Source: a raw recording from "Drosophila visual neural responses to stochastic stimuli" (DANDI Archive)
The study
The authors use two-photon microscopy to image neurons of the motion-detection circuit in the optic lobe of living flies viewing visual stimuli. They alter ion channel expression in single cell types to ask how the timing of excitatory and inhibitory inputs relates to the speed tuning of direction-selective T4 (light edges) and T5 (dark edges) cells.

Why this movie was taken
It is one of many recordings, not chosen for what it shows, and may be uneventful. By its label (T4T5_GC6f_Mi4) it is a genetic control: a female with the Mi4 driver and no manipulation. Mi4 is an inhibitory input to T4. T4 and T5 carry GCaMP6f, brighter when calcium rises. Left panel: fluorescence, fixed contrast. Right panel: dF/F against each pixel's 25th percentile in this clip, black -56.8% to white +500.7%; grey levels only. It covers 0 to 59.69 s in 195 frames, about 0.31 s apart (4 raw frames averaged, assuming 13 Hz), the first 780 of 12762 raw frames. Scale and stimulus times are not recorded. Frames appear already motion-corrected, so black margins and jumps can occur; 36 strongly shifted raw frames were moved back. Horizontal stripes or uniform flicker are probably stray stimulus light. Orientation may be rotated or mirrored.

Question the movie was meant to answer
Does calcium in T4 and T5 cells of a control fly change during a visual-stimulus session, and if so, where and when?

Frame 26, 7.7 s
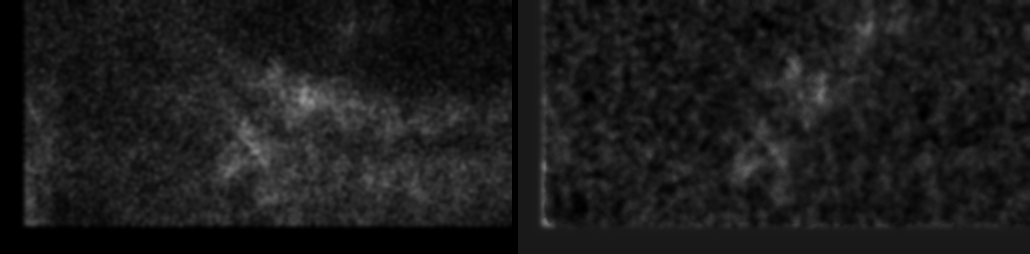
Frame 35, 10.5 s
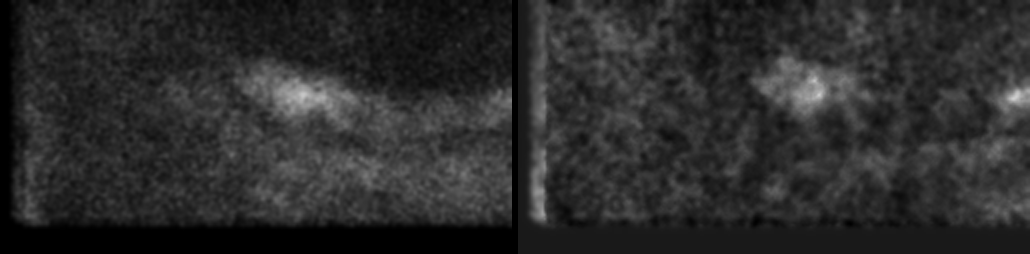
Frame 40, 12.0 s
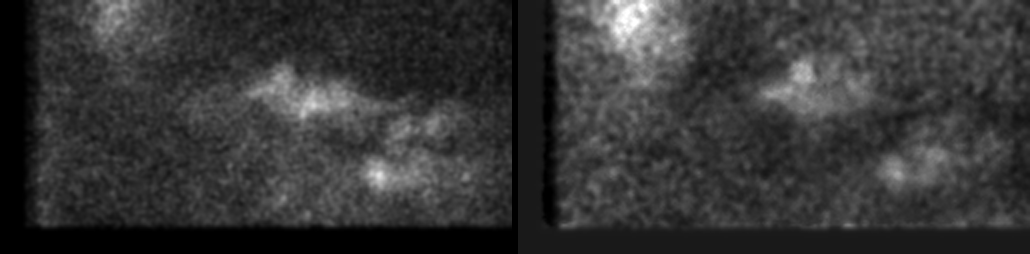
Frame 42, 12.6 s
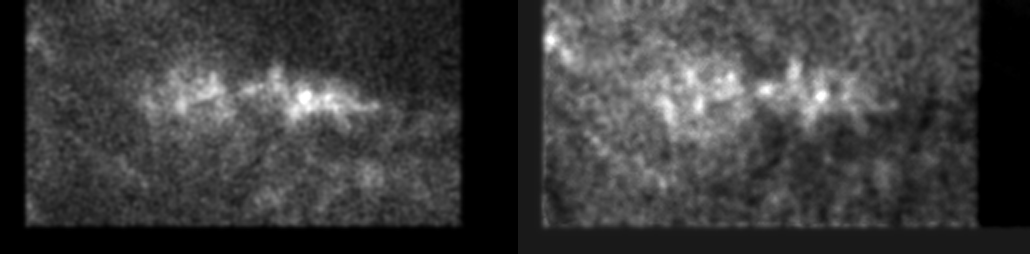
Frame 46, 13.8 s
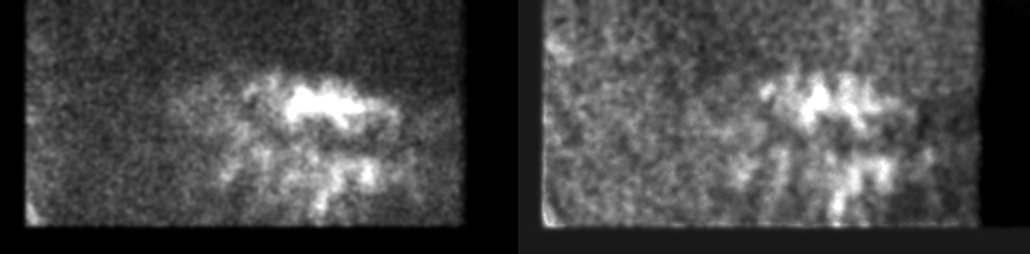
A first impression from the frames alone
The inner upper band responds early, well before the travelling zone reaches it. The inner upper band brightens sharply at 10.2 to 10.5 s, about 1 s after background light starts to rise and about 2 s before the travelling zone approaches from the dim neuropil. It then responds again in place with the zone at 12.6 to 13.8 s. At 59.4 to 59.7 s the same site brightens about 1.2 s after the next light rise. A repeat with a similar delay argues against chance or movement. Possible causes are neurites with receptive fields elsewhere on the screen, a response to the light edge's first appearance, or a second cell population overlapping this site. The waves as described in the notes do not explain two responses at one place.

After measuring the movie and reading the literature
One patch lights up before the sweeping wave
In one fly's motion-detecting nerve cells, a small patch lit up about three seconds before the wave of activity that follows a moving light edge reached it, and lit up again at the same point of a later light sweep, but the tissue also jerked at both moments and the clip ends before the second wave.

The tests that would settle this could not be run: no receptive fields, eye position or stimulus times are stored, and the clip ends during the repeat. One test came out against the reading: the tissue jerked at both early responses, by up to 17 display pixels at 9.5-10.2 s and by 8 at 59.4 s.

T4 and T5 terminals map visual space, so a moving edge should send one wave across the tissue. It does. Peak times in the first light sweep and in the reverse sweep sum to 48.9 s over 298 blocks (IQR 48.6-49.2). The inner upper site obeys this only with its third peak, at 14.15 s. Peaks at 10.8 and 12.6 s come too early. They are far above noise, and sliding the image cannot make the first (at most 280, against 738 observed).

The early response appears in 2 of 2 sweeps inferred to run in this direction, 0 of 1 reverse sweeps and 0 of 5 other flies, three of which barely test it. The full sequence is seen once. Stray light places the repeat 48.6 s later (r 0.98), good to about half a second. That it is the same stimulus is inferred: two other flies repeat their activity (r 0.67, 0.73), but the rest do not show it clearly.

What responds is uncertain. The early pattern resembles the 12.6 s peak (0.88) more than the wave (0.55), and the wave resembles the reverse sweep (0.79), hinting at two overlapping groups. Yet the early pattern matches the reverse sweep at up to 0.72, and the repeat matches several patterns about equally, and by eye the same puncta glow early and late. The first event also spread to the lower band and outer puncta without spatial order (rho -0.07); the repeat did not.

I hold two explanations about equal, near 35% each: terminals viewing an earlier part of the screen, or responses to the fly's own movement, perhaps triggered by the light. Earlier jerks of 12 and 8 pixels gave no response, but not at the start of a light edge. A fixed reflection is less likely, since nothing recurs near 38 s in the single reverse sweep.

The nearest opened paper, PMC8769539, maps T4/T5 terminals with the same kind of edges; the passages read mention no such early response. The source paper could not be opened. What is left is one site in one fly, cheaply tested in the rest of this recording.

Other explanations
1. Fly or retinal movement, or arousal, perhaps itself triggered by the stimulus (about 35%, raised, now equal). For: jerks at both onsets; the first event is broad and without order. Against: similar jerks at 0.6 and 17.5 s gave no response, though no light edge was then starting; the repeat is confined to one site.
2. Stationary reflection or screen feature (about 15%). For: in phase, without order. Against: should also light near 38 s in the reverse sweep, not seen; 0 of 5 other flies. A moving ghost edge should give an ordered wave, and the early event has none.
3. Response to first light, or one population firing twice through upstream inhibition or rebound (about 7%). Against the first: about 1 s delay, and the reverse light sweep has no early response. The second is untested.
4. Focus change, registration or processing (about 8%). Shift alone fails the test, but the jerks leave depth change open.

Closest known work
Nearest opened: PMC8769539 (passages). Same: GCaMP6f in T4/T5 terminals, full-screen light and dark edges (20 deg/s there), retinotopic terminals with overlapping subtypes. Left as new: an early, off-map response at one site, in one fly, in two sweeps; not mentioned in the passages read.
PMC10103069 (passages): retinal muscles move receptive fields by up to about 15 deg, and small retinal saccades activate visual neurons; supports the self-motion rival, but recorded LC14, not T4/T5, in the passages read.
PMC13211874 (passages): C2/C3 suppress T4 responses to full-field light and non-preferred motion; bears on the onset rival.
Abstracts only: PMC5047565 (topographic map in four lobula plate regions), PMC6797552 (second optic chiasm inversion).

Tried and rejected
Corrected from my first draft: "repeat occurs with little displacement" (wrong; 8 px step at 59.4 s) and "locked to one frame" (too strong; broad lag curve). Early ordered wave leading by 3 s: rejected (rho -0.07). Double-peak counts (main 138 of 584 blocks in sweep 1, 5 of 477 in reverse) are contaminated elsewhere by lost or shifted frames (other3 at 38.8 s, other2 and other4 near 8 s), and the "early in both" counts of a check by noise; neither is used. Stray-light lags vary across movies from 46.8 to 49.0 s, the percentile background there being partly neural. Dark sweep at the matching time (21.3-24.3 s): largest two-frame rise 68, near quiet level.
Excerpting and averaging: the 59.69 s cut hides the second half of the repeat. Four-frame averaging (0.31 s) limits timing and blurs moving frames but cannot make peaks 1.8-3.4 s apart. All traces come from the displayed fluorescence panel, not the dF/F panel. White-clipped pixels could flatten the brightest peaks. A single optical plane cannot separate depth change from calcium. Raw frames were not available.

